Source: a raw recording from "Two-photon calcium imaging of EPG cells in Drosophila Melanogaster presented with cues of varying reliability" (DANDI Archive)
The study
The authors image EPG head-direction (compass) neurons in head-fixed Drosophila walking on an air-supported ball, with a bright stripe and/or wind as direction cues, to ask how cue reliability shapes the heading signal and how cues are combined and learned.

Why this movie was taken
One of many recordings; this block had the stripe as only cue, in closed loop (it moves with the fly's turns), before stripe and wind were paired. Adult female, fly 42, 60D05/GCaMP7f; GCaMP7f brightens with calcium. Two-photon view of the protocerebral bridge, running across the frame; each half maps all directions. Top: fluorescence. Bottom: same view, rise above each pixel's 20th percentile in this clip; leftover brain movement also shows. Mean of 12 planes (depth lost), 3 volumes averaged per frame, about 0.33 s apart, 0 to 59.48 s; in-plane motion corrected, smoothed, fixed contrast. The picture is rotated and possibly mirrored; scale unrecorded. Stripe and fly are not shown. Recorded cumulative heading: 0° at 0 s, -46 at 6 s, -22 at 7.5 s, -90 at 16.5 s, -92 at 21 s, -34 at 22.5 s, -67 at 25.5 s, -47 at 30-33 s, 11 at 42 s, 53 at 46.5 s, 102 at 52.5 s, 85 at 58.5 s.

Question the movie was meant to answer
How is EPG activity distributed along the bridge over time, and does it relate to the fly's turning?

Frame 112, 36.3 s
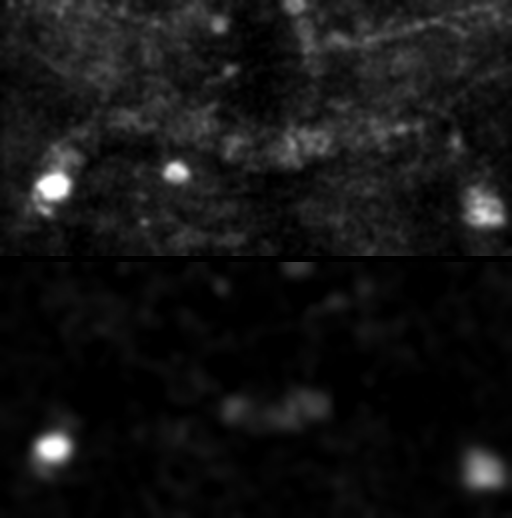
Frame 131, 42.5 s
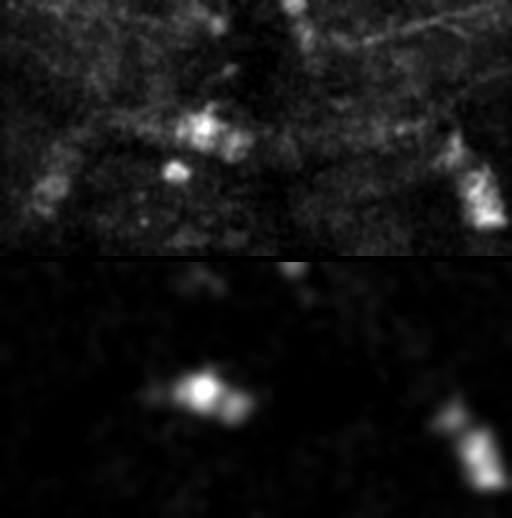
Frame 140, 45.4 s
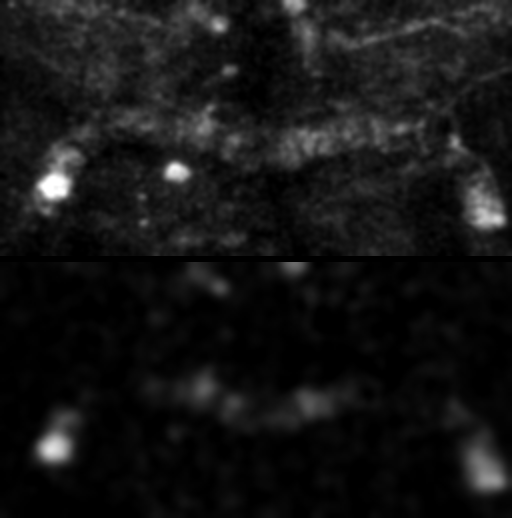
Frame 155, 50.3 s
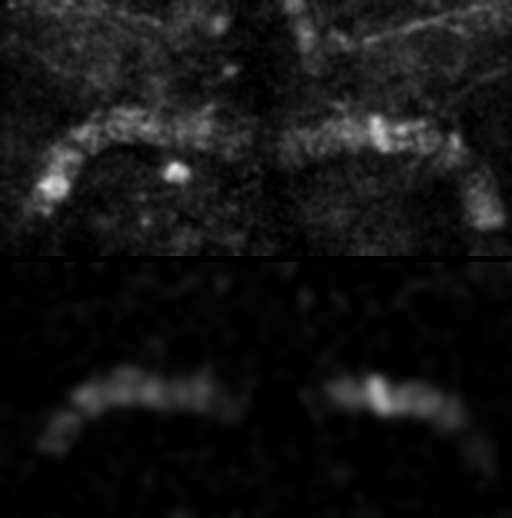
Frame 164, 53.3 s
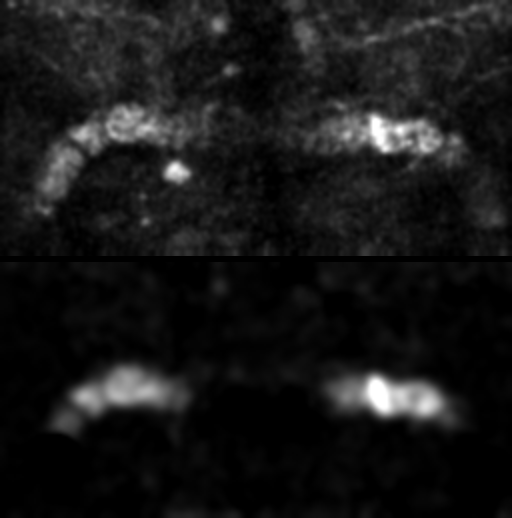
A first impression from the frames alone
The bump weakens and widens for seconds before it resets, although the fly is turning. Seen: after the strong bump at 42.5-44.1 s, calcium is lower and more spread at 45.4-49.0 s, nearly flat at 47.4 s, and then the bump re-forms and becomes the strongest of the clip. Recorded heading goes 29°, 53°, 51°, 80° at 45.0-49.5 s, so the fly is turning for part of this time. Established: amplitude is expected to rise with turning, so inactivity alone does not explain this fade. Inference: low amplitude and large width may mark conflict between self-motion and stripe input, an internal sign of uncertainty that comes before the offset change.

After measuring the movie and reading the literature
Fly compass signal weakens before one big jump
In one walking fly the brain's compass signal dropped to about half its strength for some four seconds, then briefly fell apart and re-formed pointing elsewhere, but the signal was just as weak while the fly stood still without any jump, and jumps in other flies were not preceded by fading.

The proposed meaning comes out badly. The claim was that a weak, wide bump is an internal sign of uncertainty that precedes an offset change. The fly's standing spell at 30-34.6 s has much the same bump amplitude (1.38 against 1.33) with a steady offset, which is the first reader's own refutation. In the other movies, amplitude before 12 persistent slips was below median in 6 of 12 and in the lowest quarter in 2 of 12. Regressing out forward speed, or checking stripe position, cannot be done with these data.

What is there is one real episode in one fly. EPG compass activity should rotate against the fly's turns and mostly did until about 45 s, apart from an excursion at 3 s. Bump amplitude then halved, from 2.85 to 1.55 within one frame at 45.4 s, and stayed low for about four seconds. It fell in both bridge halves, and relative to earlier frames with the bump in the same place (17th percentile). Reference structures did not change, so in-plane motion and bleaching are unlikely. Width was ordinary. The 'nearly flat' frame still holds a bump; the breakdown comes at 49.7-51.3 s, with activity spread along the bridge at normal mean dF/F. The bump re-formed 58 or 101 deg away from its earlier offset, depending on the assumed gain.

During the fade the bump crept the wrong way while the fly turned by 76 deg. Whether the fade came first is not resolved: with gain 1 the mismatch starts in the same frame, with gain 0.7 about two seconds later. It does precede the abrupt jump at 49.7 s.

One point keeps the observation from being trivial. In the standing spell the bump dims but keeps its shape (vector strength 0.71); in the fade the shape is lost (0.47). Lower walking drive may still contribute: mean dF/F follows turning (r 0.43), heading was flat at 46.5-48 s, and turning is known to raise EPG amplitude.

Could processing have made it? Each frame averages three volumes and twelve planes. Averaging neighbouring frames elsewhere does not produce such a fade, but faster jitter within a frame or an axial shift is not excluded. The clip is a one-minute excerpt chosen for turning, and heading is sampled every 1.5 s.

The source passages I read report block averages and 60-s windows, not spontaneous slips. The nearest known result is the mouse network-gain drop around realignment. What is new is one uncaused-looking fly episode; cause and mechanism are untested.

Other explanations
(1) Lower walking drive - 0.25. Established: EPG amplitude rises with turning speed (Turner-Evans 2017). For: mean dF/F dips at 47-48 s when heading is flat (53 -> 51 deg); the standing spell dims to the same amplitude; mean dF/F correlates with turning (r 0.43 here; 0.59, 0.36, 0.09, 0.04, 0.46 elsewhere). Against: fitted amplitude correlates weakly with turning (r 0.13); the drop at 45.4 s falls within a turn; normalised coherence is kept in the standing spell but not here. Forward speed unknown.
(2) Averaging or jitter of a moving bump - 0.15 alone. Each frame averages 3 volumes and 12 planes; window frames fit as mixtures of neighbouring templates (residual 0.11-0.17), which favours it. Against: further averaging of 2-5 consecutive frames elsewhere barely lowers vector magnitude (median 0.44-0.45; window 0.33; 5th percentile 0.29-0.30), so ordinary movement does not give the sustained fade. Faster jitter within a frame is not excluded.
(3) Motion, focus, bleaching - below 0.05 in plane; axial shift not wholly excluded after plane averaging.
(4) Second packet growing slowly at the future position - not supported: weight 0-0.09 before the jump against an earlier 95th percentile of 0.073, then 0.26 at 49.7 s.
(5) Chance coincidence of a common fade with a slip - 0.1 alone; the fade is in the ordinary low tail (13th percentile).

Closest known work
Nearest, opened by passages: PMC10060160 (Ajabi et al. 2023). Mouse thalamic head-direction network: landmark shifts cause a transient drop in 'network gain' whose size relates to reset speed. Same: amplitude falls around realignment. Differs: mouse, imposed shift, many resets. Left as new: one spontaneous episode in one fly, n = 1, not repeated as a rule in 5 other movies.
PMC12321575 (source, opened by passages): same preparation; amplitude and width by cue intensity and familiarity; no slip-aligned analysis found.
PMC5440168 (Turner-Evans et al. 2017, opened by passages): EPG amplitude, not half-width, varies with turning speed; shifts between bump and heading noted in darkness. No amplitude-before-slip test found.
PMC13450861 (model, opened by passages): conflict raises bump movement while the instantaneous profile stays fairly constant; contrasted with a circular-Kalman ring attractor where uncertainty lowers amplitude. Theory.
PMC9729112, PMC11365315: titles and abstract openings only.

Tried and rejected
Widening as a marker: rejected (44th percentile of clip, 62nd of position-matched frames). Fade as a rule before slips: rejected in the movies opened (6 of 12 below median, 2 of 12 in lowest quarter). Fade strictly simultaneous with mismatch: my earlier reading, withdrawn, because it holds for gain 1 but not gain 0.7. Growing second packet: not above earlier noise, while the same fit finds it from 49.7 s. Return to the original stripe offset: not found, 58 or 101 deg away. Dim bridge position, saturated end column: rejected. In-plane motion and bleaching: rejected. Limits: slip detection uses 1.5 s heading; fly 41 is dim with weak fits (R2 about 0.45) and supplies 6 of the 12 slips, fly 31 4. An earlier count of 12 for a check was wrong; it is 15.

